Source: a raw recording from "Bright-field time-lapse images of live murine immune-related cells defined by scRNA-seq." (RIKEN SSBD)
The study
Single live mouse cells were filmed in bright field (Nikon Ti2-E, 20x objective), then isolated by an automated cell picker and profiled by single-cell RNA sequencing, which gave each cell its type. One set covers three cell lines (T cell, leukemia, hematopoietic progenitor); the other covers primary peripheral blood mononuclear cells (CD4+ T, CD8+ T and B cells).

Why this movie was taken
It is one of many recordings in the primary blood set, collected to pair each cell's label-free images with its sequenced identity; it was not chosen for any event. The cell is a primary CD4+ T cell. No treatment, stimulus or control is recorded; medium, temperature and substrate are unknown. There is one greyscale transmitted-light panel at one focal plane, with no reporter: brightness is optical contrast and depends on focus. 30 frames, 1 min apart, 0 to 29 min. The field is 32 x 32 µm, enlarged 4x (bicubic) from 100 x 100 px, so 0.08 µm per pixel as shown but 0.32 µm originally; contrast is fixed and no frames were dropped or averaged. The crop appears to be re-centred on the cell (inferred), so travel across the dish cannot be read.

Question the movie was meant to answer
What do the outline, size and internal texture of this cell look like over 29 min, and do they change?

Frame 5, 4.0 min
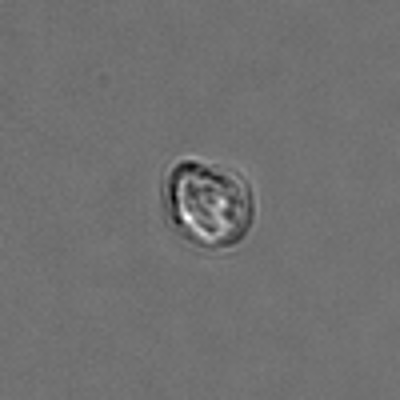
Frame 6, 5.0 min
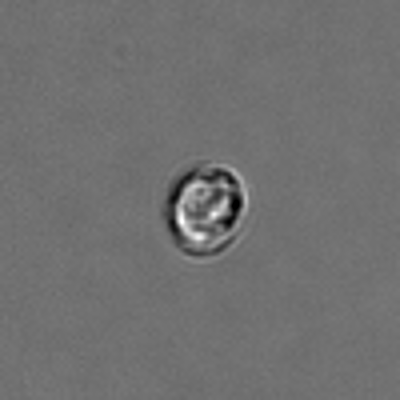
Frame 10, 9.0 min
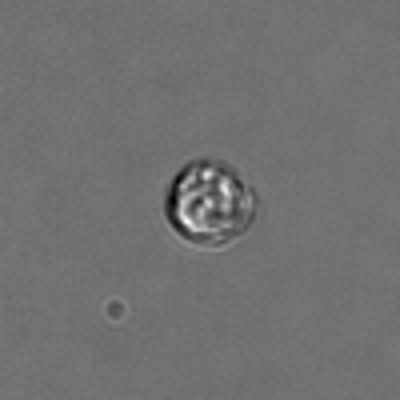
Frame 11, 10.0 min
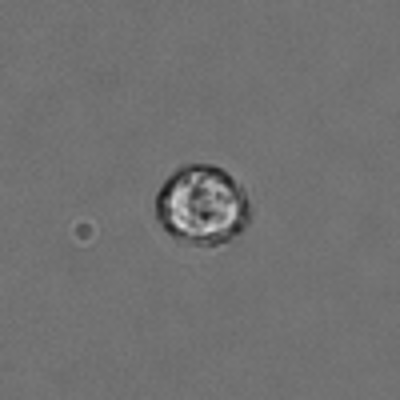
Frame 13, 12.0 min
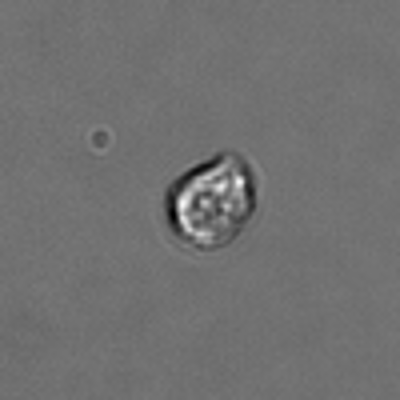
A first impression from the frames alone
Thin protrusions repeatedly shift around the margin in the same sense, toward the leading end. Frames: pale margins, nubs and folds change position in the same order several times. A pale cap on the trailing shoulder (1-3 min) is followed by a crescent on the flank (4 min) and near the leading end (5 min). A flank nub (8 min) is followed by a crescent (9) and a fringe reaching toward the leading side (10). A nub (15) is followed by a lower fold (16) and a band at the leading end (17). A veil (22) is followed by a beaded fringe (23), then a lobe near the front (24). A cap (25) is followed by a crescent (26) and a flap farther forward (27-28). The notes describe these one at a time, and note only the last as a travelling fold. Knowledge: circulating blebs and travelling actin waves exist in other cells, and membrane flow in swimming or crawling lymphocytes usually runs front to back, opposite to this order. Inference: this could be a circulating cortical wave with one handedness, or slow spin of the cell about a tilted axis. With 1 min sampling, separate protrusions could also mimic one moving feature.

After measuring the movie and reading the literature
T cell edge bumps show no clear circling
A mouse blood T cell changes its outline every minute, but of the five sequences in which bumps were said to travel round its edge in one direction, each of three edge measurements supports only one, about what chance gives, and one picture a minute is too slow to follow a single bump.

First, what is missing: imaging at 1-2 s, a cortical reporter and a surface bead, the tests that would separate a wave from separate protrusions or rolling, cannot be run here. What follows concerns one cell and five claimed sequences.

The cell is lively. Almost every minute its outline gains or loses a corner, nub or pale edge, mostly at the top, right and lower right. The first reader linked these into five sequences from the trailing shoulder along the right flank to the front. The direction of travel is sound: the background slides through the re-centred crop and gives a nearly straight 182 um path at a median 6.2 um/min. Crawling, swimming and passive drift cannot be told apart; a round CD4+ cell moves just as straight.

The travelling order does not hold up. The strongest margin feature moved clockwise in 1 of 5 sequences for outline radius, 1 of 5 for halo and 1 of 5 for rim gap: 3 of 15, where random order predicts 2.5. Kymographs tested against shuffled frames gave lag-1 z of +0.6 to +2.0; flank alone gave 0.86 to 2.11. Three of these values reach about 2 without correction, in the claimed sense, and they count against me. One radius setting gave six clockwise runs to one, and 9 of 48 settings passed p 0.05. With steps held to 100 degrees or less, none did, so the excess came from jumps too large to call a shift. Random angles contain five or more such runs in 22% of series.

The flank test has limits: inserted bumps of 1.2 um were found always, 0.8 um in 80%, 0.4 um in 6%. A small fold is not excluded. Steady in-plane spin is unlikely: a control sharing 10% of its texture was recovered easily, the real interior was not above shuffles. Out-of-plane rolling is untested; without slip it could turn the cell about 86 degrees per frame (inference). None of five other cells showed consistent circling.

The likeliest account is margin changes that renew within a minute, with focus adding halos and selection adding order. Their physical nature and cause are untested. Single-plane imaging, coarse original pixels and 1-min sampling could all have helped to produce the impression.

The nearest opened paper describes actomyosin waves travelling to the rear of swimming fly cells; transient T-cell protrusions are also known. The record has no paper text and none was found. Nothing new is left to claim.

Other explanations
1. Handed circulating cortical wave: about 4%. For: weak clockwise signs and the 6/1 radius runs. Against: 1 of 5 episodes per signal; 0 of 48 settings once steps are limited to 100 deg. Power is only 6% for 0.4 um bumps; no actin signal.
2. Whole-cell spin or rolling: about 10%. In-plane spin: interior peak correlation 0.060, 0.074, 0.044 at lags 1-3, against shuffles 0.056-0.059; a control sharing only 10% of its texture variance gave 0.17-0.18 at the right angle, so steady in-plane spin carrying that much texture is unlikely. Out-of-plane rolling is open: interior texture shift was at shuffle level (0.065 v 0.055 +- 0.012), but no rolling control was run, and rolling without slip at 6.2 um/min with a radius near 4.1 um would turn about 86 deg per frame (inference), refreshing most of the view each minute. That would fit lost texture, yet would not by itself give circling round the margin.
3. Focus and optics alone: about 11%. For: texture turns bright-centred and dark-rimmed after frame 17; plate4_68 has a fixed one-sided halo. Against: corners and nubs of the outline also change.

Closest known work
Nearest opened: PMC12148041 (passages read). Drosophila fat body cells swim by cortical actomyosin waves, 86% travelling over the surface, 91% of waves in the rear half; it cites rearward cortical flow in swimming T lymphocytes. Same: moving, deforming cells with changing surface. Differs: LifeAct evidence, waves travel to the rear, no handedness, other cell type. PMC7028084 (passages read): mouse cytotoxic T cells with reduced Arp3 make transient balloon-like protrusions at the leading edge. Same: transient T-cell protrusions. Differs: knockdown, activated cells, no circling. Abstracts only: PMC12936205 (outward waves at the lymphocyte synapse), PMC8982894 (contraction waves round mouse blastomeres), PMC3212573 (amoeboid walking, gliding, swimming). Checks found nothing on one-handed circling in lymphocytes. Left as new: nothing, since the circling is not established.

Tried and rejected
A noise-scaled threshold gave uneven outlines (noise estimate jumped between 1.5 and 3 grey levels) and was replaced by a fixed one. The 6/1 radius run count was rejected because it fails at other thresholds and when steps are limited to 100 deg. Path-relative kymographs and interior rotation gave nothing. The dark ringed spot in frames 9-14 moves with the background pattern (-1,-39 px in frames 9-10), so it is fixed to dish or optics, not shed by the cell (inference). Stage drift as the cause of travel cannot be settled; the same-plate CD8+ cell moved only 0.7 um/min.
Processing: nothing was averaged or projected over time, but the 4x bicubic enlargement, 0.32 um original pixels, single focal plane, re-centring and 1-min sampling could blur small bumps, create halos and alias separate events into apparent motion. Choosing five stretches out of 30 frames could itself produce the order.

